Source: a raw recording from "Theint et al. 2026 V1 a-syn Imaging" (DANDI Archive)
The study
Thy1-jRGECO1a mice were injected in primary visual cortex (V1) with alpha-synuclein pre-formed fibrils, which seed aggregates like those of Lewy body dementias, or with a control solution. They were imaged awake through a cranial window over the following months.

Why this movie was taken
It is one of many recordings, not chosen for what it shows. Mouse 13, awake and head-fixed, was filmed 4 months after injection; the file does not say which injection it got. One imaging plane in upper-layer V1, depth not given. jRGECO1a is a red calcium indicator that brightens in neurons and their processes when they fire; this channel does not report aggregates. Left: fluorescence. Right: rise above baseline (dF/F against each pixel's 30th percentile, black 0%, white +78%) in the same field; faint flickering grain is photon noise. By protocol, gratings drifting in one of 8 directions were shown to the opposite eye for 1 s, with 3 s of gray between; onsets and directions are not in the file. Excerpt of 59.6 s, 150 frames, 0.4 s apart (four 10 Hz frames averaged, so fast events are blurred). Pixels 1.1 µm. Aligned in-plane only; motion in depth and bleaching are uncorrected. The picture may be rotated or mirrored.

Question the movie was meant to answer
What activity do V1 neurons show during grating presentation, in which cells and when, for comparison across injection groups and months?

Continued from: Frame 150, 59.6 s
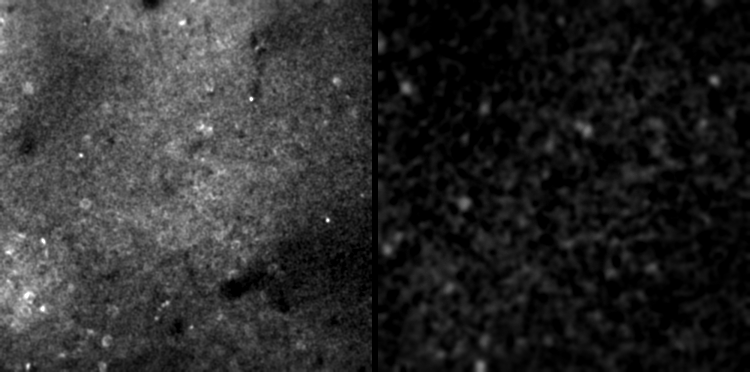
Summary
Upper-layer V1 works here as a dense, mainly excitatory network in which few neurons are strongly active at once: typically 2, and at most 12, of the 100 most active cells exceed 30% above baseline. Spiking admits calcium, jRGECO1a brightens, and the signal fades fast, halving in under 0.2 s in these mice [PMC6181368]. Most bright episodes lasted 0.4 to 1.2 s, but a lower-left neuron stayed saturated from 4.8 to 7.2 s, probably through repeated firing. Small active groups replaced one another, as at 1.2, 12.8, 21.2, 33.2, 41.6 and 45.6 s.

Neuropil, which pools axons and dendrites, rose broadly at 5.2, 15.6, 24.8, 39.6, 55.6 and 58.0 s, among other times, and fell across the field at 10.0, 18.4, 30.0, 46.4 and 54.0 s. Bright dots kept their contrast through these swings, so they reflect calcium rather than focus or light. The tissue clearly shifted in depth only at 1.6 to 4.0 s, with slighter, brief shifts near 13.2, 17.2 and 25.2 to 26.0 s.

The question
The movie answers much of it for this mouse. Sparse, changing groups fire in time with the 4 s protocol: 42 of the 100 most active cells follow a 4.0 s period, against 0 to 4 at other periods tested, and most prefer one of two times about 1.6 s apart. That could be grating onset and offset, but onset times are not in the file. Ensembles recur best after 32 s, or eight cycles: 1.2 with 33.2 s, 9.6 with 41.6 s, 13.6 with 45.6 s, 21.6 with 53.6 s and 25.6 with 57.6 s. This is what direction-selective cells should do if eight directions return in a fixed order, an inference the file does not confirm. The bright dots show no consistent 4 s rhythm, which argues against stimulus-linked movement, although arousal may scale the responses. Actual directions cannot be named, and one mouse of unstated injection at one age allows no comparison of groups or months.

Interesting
1. The 32 s recurrence suggests that direction tuning could be read here without stimulus files. A second recording of this mouse shows the same best lag, but two other mice do not, so their order may differ or their tuning may be weaker. Confidence is high for the recurrence and moderate for its cause; test with the stimulus log.

2. Two touching central neurons fire separately (left at 8.8 to 9.6, 41.6 and 53.2 s; right at 16.0, 27.6 and 40.4 s) and are uncorrelated. This fits the mixed arrangement of preferences in rodent V1 [PMC5078743]. Confidence is moderate to high; test with known directions over many trials.

3. Somata and neuropil rise together within one 0.4 s step, yet the pair at 45.2 to 45.6 s fired on falling neuropil. Field-wide lows may reflect withdrawn visual or arousal input. Confidence is low; test with pupil, running and stimulus records.

4. Bright dots and a short beaded row near the bottom ignore the activity. The dots could be lysosomal indicator or lipofuscin; the row could be axonal varicosities or a damaged neurite. Their persistence is well supported, their identity is not. Test with z-stacks, spectral imaging, and later lysosomal and phosphorylated alpha-synuclein staining against control mice.

